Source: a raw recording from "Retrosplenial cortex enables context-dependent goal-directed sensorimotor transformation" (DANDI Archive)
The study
Thirsty head-fixed mice lick for water after a brief whisker deflection, rewarded only in one of two background noises; licking after a tone is always rewarded. The authors ask how context changes cortical activity between sensation and movement.

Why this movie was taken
One of many sessions combining widefield imaging with a blue laser aimed at one cortical site per trial, to excite inhibitory neurons (VGAT-ChR2, inferred, not stated in the file). Awake mouse PB188, left dorsal cortex through the skull, jRGECO1a (brighter = more population calcium; single cells unresolved). One dF/F panel, black -2.7%, white +9.8%; anterior right, lateral up, midline at bottom; top right corner is outside the brain. Pixels 27.8 µm. Four 5 s trials are joined, so the picture jumps every 5 s; 0.1 s per frame (5 raw frames averaged). Laser and trial start together, laser lasting 1 s: 1 s no stimulus, pink noise (whisker rewarded), laser x 94%, y 89%; 6 s no stimulus, x 49%, y 17%; 11 s tone, brown noise (whisker unrewarded), x 72%, y 31%, lick ~11.3 s, water; 16 s whisker, control site off left edge, lick ~16.3 s, no water. Limits: a bright laser spot is artefact; blood volume and motion are uncorrected; other movements are unlisted.

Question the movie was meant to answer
Does cortical activity change around each stimulus, laser pulse or lick, and if so where and when?

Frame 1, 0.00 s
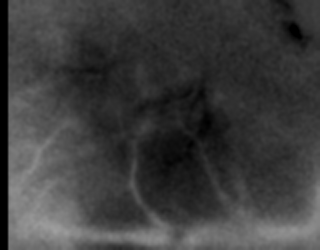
This is the left dorsal cortex of an awake, thirsty mouse: whisker, tone and visual sensory areas behind and to the side, limb and motor areas toward the middle and front, and retrosplenial cortex along the posterior midline. When neurons fire, calcium enters and jRGECO1a brightens, so each point sums many cells and their processes. In trained mice, a whisker deflection typically excites barrel cortex first, then frontal motor areas, and licking engages widespread sensorimotor cortex. Local inhibitory neurons restrain this spread. The blue laser should drive them through channelrhodopsin, silencing nearby excitatory cells, so the experiment can ask which area is needed to turn a sensation, in its noise context, into a lick. The first target, due at 1 s, lies far anterior near the midline, probably in secondary motor cortex.

For now the cortex is in its ongoing, unstimulated state, one second before the first laser pulse. Activity is low and uneven: medial central cortex, probably limb sensorimotor, sits slightly below baseline, while posteromedial cortex is modestly above it. That may reflect spontaneous activity or arousal. However, the brightest signal follows the midline and branching surface vessels, so blood volume or slight brain motion contributes, and calcium alone cannot be inferred there.

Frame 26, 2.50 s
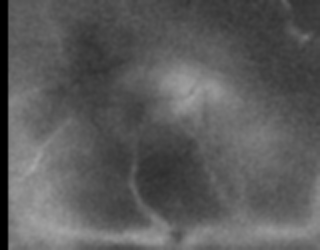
Laser stimulation coincides with two opposite cortical responses, neither centred on the anterior target. Posterior cortex, probably visual, gains over 2% dF/F between 0.1 and 0.2 s after laser onset, holds it through the pulse and fades from 2.1 s; the mouse may be seeing the blue light. Meanwhile tongue and jaw sensorimotor cortex, over 4 mm from the target, starts falling at 1.2 s, drops below the display floor across a broad area at 1.7 s and recovers by 2.1 s, just after the laser ends. Direct photoinhibition in such mice reaches about 1 mm (PMC6892606), so at this distance lost frontal excitation is likelier than local silencing, which is not evident at the target. In other recordings from ChR2 mice in this dataset, most laser pulses on cortex without a lick lowered this region, while off-cortex pulses did not do so consistently. A laser effect is therefore plausible, but a spontaneous lull cannot be excluded in one trial.

After the laser, face somatosensory cortex brightens, first in a lateral patch and by 2.5 s as a band reaching from tongue and jaw cortex toward frontal motor cortex. This could be rebound from inhibition or unlisted movement; similar but weaker patches had already come and gone before the laser, without any stimulus.

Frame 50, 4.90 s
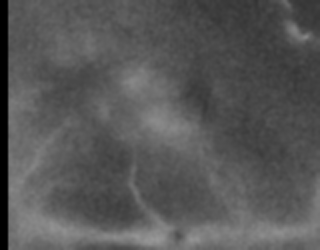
Face somatosensory cortex, probably lip, nose or jaw areas between barrel and tongue cortex, is now firing in repeated bursts with no stimulus, laser or listed lick. The same small region ignites at 2.9, 3.7 and 4.5 s, reaching about 6, 9 and 9% dF/F, and each of the two strong bursts fades within 0.4 s. Activity shifts medially and weakens at 3.3 s, and after the 3.7 s peak it moves forward into tongue and jaw cortex by 3.9 s, so one recurring focus probably recruits its neighbours. Frontal motor cortex brightens weakly with the two strong bursts, consistent with known sensory-motor coupling. Unlisted jaw, whisker or grooming movements could drive this, as could internally generated activity. Such fast, local changes beside stable vessels fit neuronal calcium better than slow blood-volume change.

Between the strong bursts, at 4.1–4.2 s, tongue and jaw sensorimotor cortex dips to about -1%. Because the laser is off, modest dips here need no silencing, but this one is much shallower and narrower than the 1.7 s fall and does not reproduce it. Bursts this late need not be rebound. By 4.9 s only faint patches remain.

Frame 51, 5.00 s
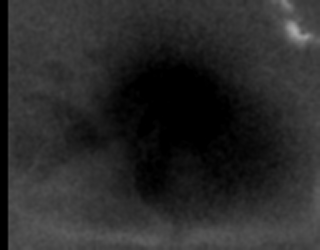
The mouse is now in a new trial, one second before its laser and no-stimulus period, and its central sensorimotor cortex is in a low-activity state. This is a join between trials, so the bursts of the last trial did not collapse within 0.1 s. Population calcium is below the display floor across a broad area centred on tongue and jaw somatosensory cortex and reaching barrel and limb areas, with a weaker deficit into frontal motor cortex. Posterior and midline areas stay nearer baseline.

Neurons there are probably firing less than is usual for this clip, perhaps in a quiet pause between movements; in a related whisker task, mice transiently suppressed orofacial cortex while withholding licks (PMC8285666). Nearly the whole field, vessels included, also sits about 2% lower than before the join, so a different blood volume, brain position or baseline contributes.

With no laser on, this dip matches the 1.7 s fall in place and extent, so frontal silencing is not needed to produce such a state. It also gives the coming laser pulse a low starting point, so later brightening could be simple recovery.

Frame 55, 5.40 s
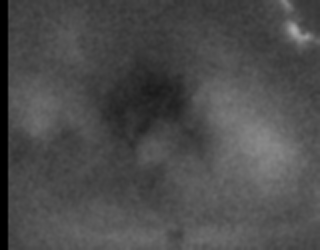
The cortex leaves its low-activity state spontaneously, before any laser or stimulus, and posterior areas change first. By 5.1 s two posterior patches, probably visual laterally and retrosplenial or medial visual cortex near the midline, are brightening while central sensorimotor cortex stays near or below the display floor through 5.2 s. Frontal and tongue-jaw motor cortex then rises by nearly 3% within 0.1 s at 5.3 s. By 5.4 s population calcium has risen in a band running from frontal motor cortex back toward anterior somatosensory cortex, with a small patch in medial, probably limb, cortex; the posteromedial patch has faded, a lateral one persists, and cortex around the barrel field still lags below baseline.

This sequence could be a spontaneous wave, or a change in arousal or movement that recruits motor areas; a few frames cannot show that posterior activity drives frontal activity. Recovery this quick is too fast for blood volume alone, so the dip was probably largely reduced firing. Much of the recovery now precedes the 6 s laser, so the low starting point I warned about has mostly gone.

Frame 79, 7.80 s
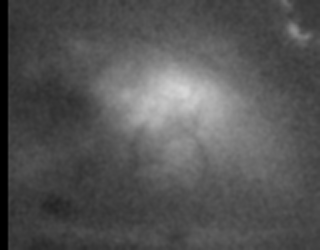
Sensorimotor cortex surges before the second laser pulse, then falls and stays low in one core until the laser ends. At 5.7 s population calcium peaks near 6% from face somatosensory to frontal motor cortex, while posterior cortex briefly dips. Activity is already declining when the laser starts at 6.0 s; at 6.1 s tongue and jaw, limb and frontal cortex drop sharply below baseline together. The laser may deepen this fall but did not begin it.

Posterior cortex, probably visual, rises at 6.1 s, the same delay as in the first pulse despite a different target, peaks around 6.6 s and thins to an arc by 7.0 s. Its return strengthens the idea that the mouse sees the light. The dip narrows to tongue and jaw somatosensory cortex, about 1.6 mm medial to the lateral target and close to the core of the first laser dip. Spreading inhibition could explain it, as could a spontaneous lull. The target itself shows only a faint vessel-patterned glow, probably laser artefact, so local silencing cannot be judged there.

By 7.1 s, within 0.2 s of laser offset, tongue-jaw and barrel cortex rise by about 3%, with the medial, probably limb, patch. That timing fits release from inhibition. A second surge builds from 7.6 s to about 7.5% at 7.8 s, reaching frontal cortex, while retrosplenial and visual cortex fall; movement could drive this later part, as at 3.7 and 4.5 s.

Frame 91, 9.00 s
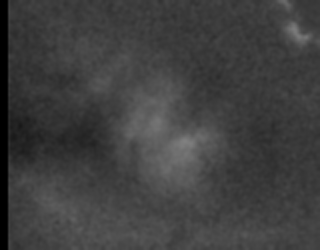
Somatosensory cortex stays active for about a second after its surge, then weakens by 9.0 s to central and medial patches. Within that period population calcium keeps regrouping: at 8.0 s it splits into posterior, anterolateral and medial, probably limb, patches; the anterolateral patch outlasts the posterior one at 8.2 s; a posteromedial focus flares at 8.6 s; three separate patches remain at 8.8 s. Shifting recruitment of body-part areas would fit unlisted whisking or limb movement, and such prolonged, re-igniting activity is hard to explain by post-laser rebound alone.

Posterior cortex, probably visual, flickers the other way. After a brief band of activity at 8.0–8.2 s, it darkens from its posterior edge at 8.4 s, returns to baseline at 8.5 s, falls again at 8.6 and 8.8 s and recovers at 8.9 s. Swings of about 2% in 0.1 s are too fast for blood volume, and also fast for jRGECO1a, whose signal takes about 0.4 s to halve in mouse visual cortex (PMC4846379), so motion may add to them. Awake mice can show brief 5 Hz oscillations in visual and retrosplenial cortex (PMC12894671), one possible source. This tempers my light-response idea: posterior changes may be partly spontaneous.

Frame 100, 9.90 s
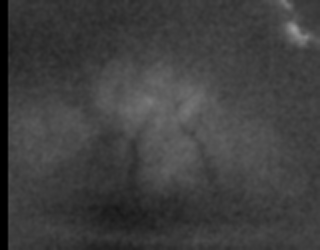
Somatosensory cortex re-ignites without any stimulus or laser, in a burst that moves between areas. Population calcium flares at 9.1 s in face somatosensory cortex, at about 5%, then shifts backward into barrel cortex by 9.2 s while the medial, probably limb, patch dims. The barrel activity fades gradually and is mostly gone by 9.5 s, as the medial patch returns, peaking near 9.4 s and again, more weakly, near 9.7 s; lateral patches rejoin by 9.9 s. Face, whisker and limb movements in turn could drive this, as could spontaneous activity.

Posterior cortex, probably visual, brightens from 9.3 s and stays modestly active, at about 1%, alongside sensorimotor cortex, so the two do not strictly alternate. Posteromedial, probably retrosplenial, cortex instead darkens at 9.8–9.9 s, probably through reduced firing given the speed. Vessels flanking the medial patch also stand out darker, so activity-driven blood inflow, typically delayed by about a second, may contribute.

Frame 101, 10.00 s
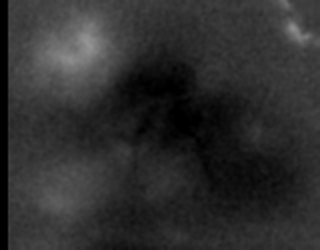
This is another trial join, so the somatosensory burst did not collapse in 0.1 s. The mouse is now in the brown-noise trial, one second before its laser and tone, and again sensorimotor cortex is quiet while posterior cortex is active. Population calcium is near or below the display floor from lateral somatosensory cortex into frontal motor cortex, while posterolateral cortex, which matches the atlas position of auditory cortex, is strongly active at about 4%. A weaker posteromedial patch, probably retrosplenial or medial visual, accompanies it.

The quiet sensorimotor state resembles 5.1–5.2 s, so it recurs without laser or a discrete stimulus. Reduced firing during stillness is plausible: many similar tasks require a no-lick period before each trial, though that is not stated here. Blood volume could also contribute to the dip. The auditory activity precedes the tone, so it cannot be a tone response; the background noise or an unlisted sound may drive it, but neither can be tested here. The dip nears the coming anterolateral target, beside tongue and jaw motor cortex, so later darkness there need not be laser silencing.

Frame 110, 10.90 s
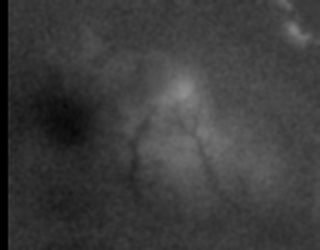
Sensorimotor cortex switches from quiet to active before the tone or laser, repeating the spontaneous recovery seen at 5.1–5.4 s. Tongue-jaw and frontal motor cortex flash briefly at 10.1 s in two foci that are mostly gone by 10.2 s. The central dip meanwhile extends backward, deepens around barrel cortex at 10.3 s, then breaks up as barrel and limb cortex rise at 10.5 s. By 10.6 s population calcium is raised from the medial, probably limb, patch into frontal cortex; by 10.9 s activity concentrates medially and in a small lateral focus in tongue or other face somatosensory cortex.

Posterior cortex moves the other way. Auditory cortex fades steadily from about 3.4 to 0.6%, and an adjacent area, probably visual, low since 10.1 s, stays as an isolated dark patch and is near the display floor at 10.8 s. This partly revives the alternation idea that 9.3–9.9 s had weakened, perhaps driven by movement or arousal; blood volume may deepen the darkness.

The coming anterolateral target is now near baseline, which eases my concern about the dip, but ongoing activity could still mimic a tone or lick response.

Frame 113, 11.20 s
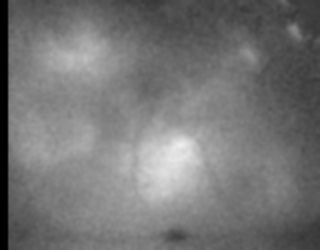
The tone sends a rapid wave of activity through cortex, from sensory areas to sensorimotor areas, before the recorded lick. Population calcium rises within the first 0.1 s in auditory cortex, peaks there at 11.1 s near 6–7% and is easing by 11.2 s. That prompt onset fits a tone response; the same mouse shows it in a tone trial from another recording with the laser off cortex. Neighbouring visual cortex rebounds from its dip and forms a band from 11.1 s, perhaps seeing the light again.

Medial, probably limb, cortex begins to rise at 11.1 s and surges past 8% at 11.2 s, amid a widespread rise. Preceding the lick at about 11.3 s, this could reflect motor preparation or early body movement, but not reward. The comparison tone trial has the same medial rise before its lick, so this laser target is not needed for it.

The focus in face somatosensory cortex weakens sharply at laser onset; it lies about 1.4 mm behind and medial to the target, so spreading inhibition is possible. The small glow near the target is probably laser artefact, so silencing at the target itself remains unproven. Unlike the two earlier pulses, this one brings activation to medial sensorimotor cortex, so the laser alone does not dictate a central dip.

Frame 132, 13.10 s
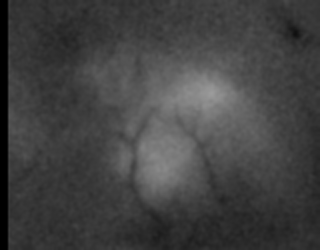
Licking and water intake now probably sustain activity in sensorimotor cortex after the tone response fades. By 11.5 s auditory cortex has quietened, while the medial, probably limb, patch has peaked at the display limit and a second patch appears in tongue and jaw somatosensory cortex, just after the recorded lick. Touch, tongue movement, reward arousal and body movement could all contribute.

This second patch lies about 1 mm from the laser target. It holds near 6% while the laser is on, then climbs to about 9% by 12.2 s, within 0.2 s of offset, as a band reaches frontal motor cortex and the medial patch surges again. In the same mouse's tone trial from another recording with the laser off cortex, this area reached 9% within 0.4 s of the tone. Partial inhibition followed by release therefore fits, though continued or stronger licking could do the same. The small glow near the target goes out with the laser, supporting artefact there.

The medial patch stays saturated until 12.6 s, then falls steeply. By 13.1 s frontal, posterior and midline cortex are near baseline, but medial and tongue-jaw patches remain moderately active at about 4%. Flanking vessels are darker, fitting delayed blood inflow.

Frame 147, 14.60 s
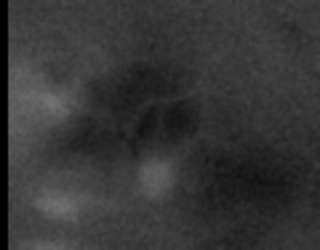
Sensorimotor cortex stays active for over a second more, probably with continued licking or other movement, fading gradually before a final drop into the quiet state seen at earlier trial starts. From 13.1 to 13.6 s the tongue-jaw somatosensory activity extends backward into a band, while the medial, probably limb, patch slowly dims.

Posteromedial, probably retrosplenial, cortex meanwhile darkens, deepest at 13.7–13.8 s, partly recovers by 14.1 s, when separate posterior patches appear, and dips again at 14.3 s. At 14.4 s nearly all of sensorimotor and midline cortex rises together for about 0.1 s, and the posterolateral patch, probably visual, lies farther back. Within 0.2 s central and frontal cortex then fall below their surroundings, sparing a small medial focus, as lateral and medial posterior patches stand out.

This laser-free switch gives some support to alternation between posterior and sensorimotor states, perhaps as movement stops. Its speed fits reduced firing, but such brief, shared jumps and the changing contrast at the anterolateral brain edge mean motion may contribute.

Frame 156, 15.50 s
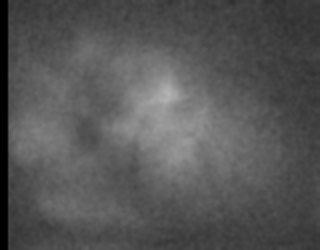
Sensorimotor cortex ends the tone trial quiet, then, after the 15.0 s trial join, becomes strongly active before the whisker stimulus or laser. At 14.7 s central, frontal and lateral posterior cortex are all low together, around the display floor in places, with only the medial, probably limb, focus standing out. By 14.8–14.9 s posterior cortex is active again while central and frontal calcium stays low and the medial focus fades. The two systems can therefore be low together or opposed, rather than strictly alternating.

The new trial begins nearer baseline centrally, with activity at the posterior edge. By 15.2 s visual cortex, probably, has darkened in an arc while central cortex rises, and at 15.3 s it drops to the display floor for about 0.1 s. Medial sensorimotor cortex surges at 15.4 s; at 15.5 s activity spreads laterally, with a bright focus in face somatosensory cortex and weaker frontal involvement. Posterior cortex recovers alongside it, again arguing against strict alternation.

Limb, face or whisker movement, or arousal, could recruit these areas. This is the third spontaneous pre-stimulus rise after a join, so a whisker response at 16 s must be judged against an already active cortex.

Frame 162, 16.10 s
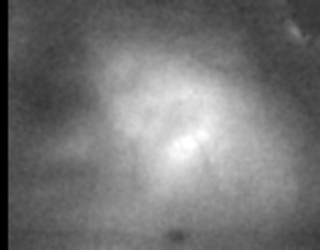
Sensorimotor cortex, already active, surges almost everywhere just after the whisker deflection. Before it, face somatosensory cortex peaks near 15.6 s, then population calcium spreads into a band reaching frontal motor cortex by 15.9 s, probably with unlisted movement or arousal. At 16.0 s the strongest lateral activity shifts backward toward barrel cortex, which gains about 1%, and a small medial focus appears. In another recording this mouse's barrel cortex rose by 1–2% at the same moment in whisker trials without a lick, so this is plausibly the first whisker response, though the foci had already been drifting.

By 16.1 s the medial, probably limb, patch nears saturation and frontal cortex brightens strongly, before the lick at about 16.3 s. The tone evoked a similar medial surge before its lick, so a shared motor preparation or body movement is likely. New contrast at the anterolateral bone edge and a dark midline spot suggest brain motion, which may inflate the broad rise.

The off-cortex laser does not excite visual cortex, whose patch fades at 16.0 s; auditory cortex nearby is dark from 16.2 s. In other off-cortex trials from ChR2 mice visual cortex usually fell too, so stray light may inhibit posterior cortex, and a simple visible-light response becomes less likely.

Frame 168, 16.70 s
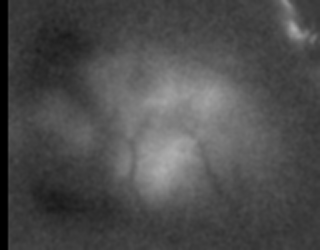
Sensorimotor cortex narrows from a broad surge to two areas around the unrewarded lick, then quietens. Frontal and lateral calcium starts to fall by 16.3 s, while the medial, probably limb, patch stays saturated until 16.4 s and extends backward. As the surge recedes, a second patch stands out in anterior somatosensory cortex, perhaps mouth and tongue. The tone trial showed a similar pair after its lick, so neither patch needs water; licking and accompanying body movement fit better.

Both weaken by 16.7 s, with the laser still on. Missing reward could shorten the response, but the tone trial also eased about 0.5 s after its lick before surging again. The bone edge flares at 16.3–16.4 s, suggesting lick-related brain motion.

Posteromedial, probably retrosplenial, cortex darkens abruptly at 16.7 s, too fast for blood volume alone, while weak visual activity persists. Darkening vessels beside the medial patch fit delayed blood inflow.

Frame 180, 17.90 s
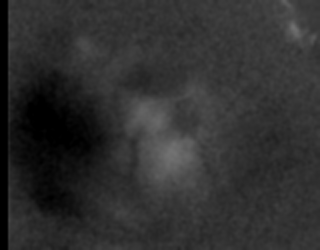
Sensorimotor cortex re-ignites as the laser ends, although this laser was off cortex and the mouse received no water. Population calcium eases until 16.9 s, then from 17.0 s rises in tongue-jaw somatosensory cortex and more posteriorly, between the medial, probably limb, patch and barrel cortex. The posterior focus peaks at 17.5 s, near 7%, while the medial patch stays moderate. Rebound from local inhibition is therefore not needed for such a rise, but this one is slower and smaller than the steps after the three on-cortex pulses, by about 1% rather than 2–3% per 0.1 s. My suggestion that missing reward shortens the response weakens. Continued licking, whisking or body movement fits better.

Posterior cortex, probably visual and retrosplenial, falls below the display floor at 17.1 s for about 0.1 s, recovers fully at 17.2 s, and flickers until it falls again laterally by 17.6–17.9 s. The first fall could follow laser offset; the second cannot readily be explained that way. Their speed excludes blood volume as the main cause; reduced firing, perhaps a brief oscillation, or motion could contribute. By 17.9 s somatosensory activity has also collapsed to weak medial and central patches, so the two systems are not strictly alternating.

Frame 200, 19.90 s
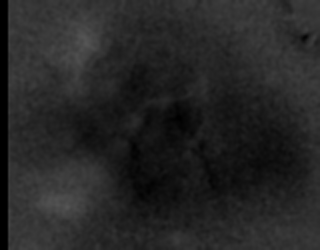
Visual and sensorimotor cortex swing between opposite states with no laser, stimulus or listed lick, and the trial ends with sensorimotor cortex quiet. The somatosensory collapse at 17.9 s was only a pause: by 18.2 s population calcium rises moderately, to about 3%, in the medial, probably limb, patch and an arc of more lateral somatosensory cortex, while posterior, probably visual, cortex stays below the display floor. By 18.6 s visual cortex has recovered and the arc has faded; by 18.9 s visual cortex is broadly active, plausibly rebounding, alongside the persistent medial patch. From 19.1 to 19.2 s it stays bright as tongue-jaw and frontal cortex darken, reaching the floor in places. Face and tongue-jaw cortex then flashes at 19.5 s, with a weaker flash at 19.8 s, each lasting about 0.1–0.2 s, and by 19.9 s central and frontal cortex are low, with two weak posterior patches.

The overlap at 18.9 s again argues against strict alternation. Movement or arousal could drive both systems. Because laser-free swings are this large, a single dip or surge cannot be assigned to laser silencing by itself; repeated trials with off-cortex controls are needed. Darker vessels suggest a blood-volume contribution to the final dip.

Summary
Dorsal cortex links sensation to movement. Sensory areas excite sensorimotor and frontal cortex, while local inhibitory neurons restrain the spread; jRGECO1a reports the summed calcium. In this mouse, ongoing activity was nearly as large as anything evoked. Sensorimotor cortex repeatedly rose before any stimulus (5.1–5.4, 10.1–10.9, 15.2–15.5 s) and burst without laser or listed lick (2.9, 3.7, 4.5, 9.1–9.9 s), the first three bursts igniting the same face somatosensory spot, probably with unlisted movement or arousal. Posterior, probably visual, cortex sometimes swung the opposite way, but rose with sensorimotor cortex around the tone and in much of the last trial, so the two do not strictly alternate.

The first two laser pulses coincided with posterior brightening within 0.2 s and dips centred on tongue and jaw somatosensory cortex (1.2–2.0, 6.1–7.0 s) that ended within 0.2 s of laser offset. The tone was followed by auditory activity within 0.1 s and a medial, probably limb, rise from 11.1 s; the whisker deflection by a broad surge at 16.1 s. Around both licks, medial and tongue-jaw patches were active; tongue-jaw activity rose again later (12.1–12.5, 17.0–17.5 s), strongly only after the tone. Darker vessels suggest that blood inflow sometimes followed.

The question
Partly. Activity clearly changes around the tone, whisker deflection and both licks. After the tone, auditory cortex rises first (11.0–11.1 s), then medial sensorimotor cortex (11.1–11.2 s), before the lick. After the whisker deflection, activity shifts backward toward barrel cortex at 16.0 s and surges medially and frontally at 16.1 s, but from an already active cortex (15.5 s). Two similar patches follow each lick, with or without water.

A laser effect is likely but distant and not proven by these trials alone. Tongue-jaw cortex steps up by about 2–3% within 0.2 s of the end of all three on-cortex pulses, but only weakly after the off-cortex one. In other recordings from ChR2 mice in this dataset, most on-cortex pulses without a lick lowered this region, while off-cortex pulses, or pulses in a mouse probably without ChR2, did not do so consistently. Silencing spreads about 1 mm beyond the light and is followed by rebound in such mice (PMC6892606). Still, a matching dip occurs without laser at 5.0 s, the 6.1 s fall began before its laser, and no target shows clear silencing because of the light artefact. Context cannot be separated from stimulus and reward here.

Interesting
First, all three later trials show sensorimotor cortex rising within the second before the stimulus, from clear quiet at 5.0 and 10.0 s. The mouse may be stirring, or anticipating the trial. I am fairly sure of the rise, unsure of its cause. Average many trials, including randomised start times, with face and limb video.

Second, lasers at separate sites, one over 4 mm away, coincide with dips in the same tongue-jaw region. Orofacial cortex is suppressed when mice withhold licks in a related task (PMC8285666), so it may be a shared target of withdrawn excitation. I am moderately confident. Average this region by laser site against off-cortex pulses and ChR2-free mice, with spike recordings to avoid the artefact.

Third, posterior cortex can fall and recover by 3–4% within 0.2 s (5.7, 14.7, 15.3, 17.1 s), fast for an indicator whose signal takes about 0.4 s to halve (PMC4846379). Brief 5 Hz oscillations, known in visual and retrosplenial cortex (PMC12894671), or motion might cause this; confidence is low. Use the full frame rate, motion correction and pupil tracking.

Fourth, the medial patch surges before both licks, after different stimuli, and does so in this mouse's tone trial with the laser off cortex. It may carry shared motor preparation or body movement. Compare hits, misses and spontaneous licks, aligned to first tongue or limb movement, after mapping limb areas in this mouse.

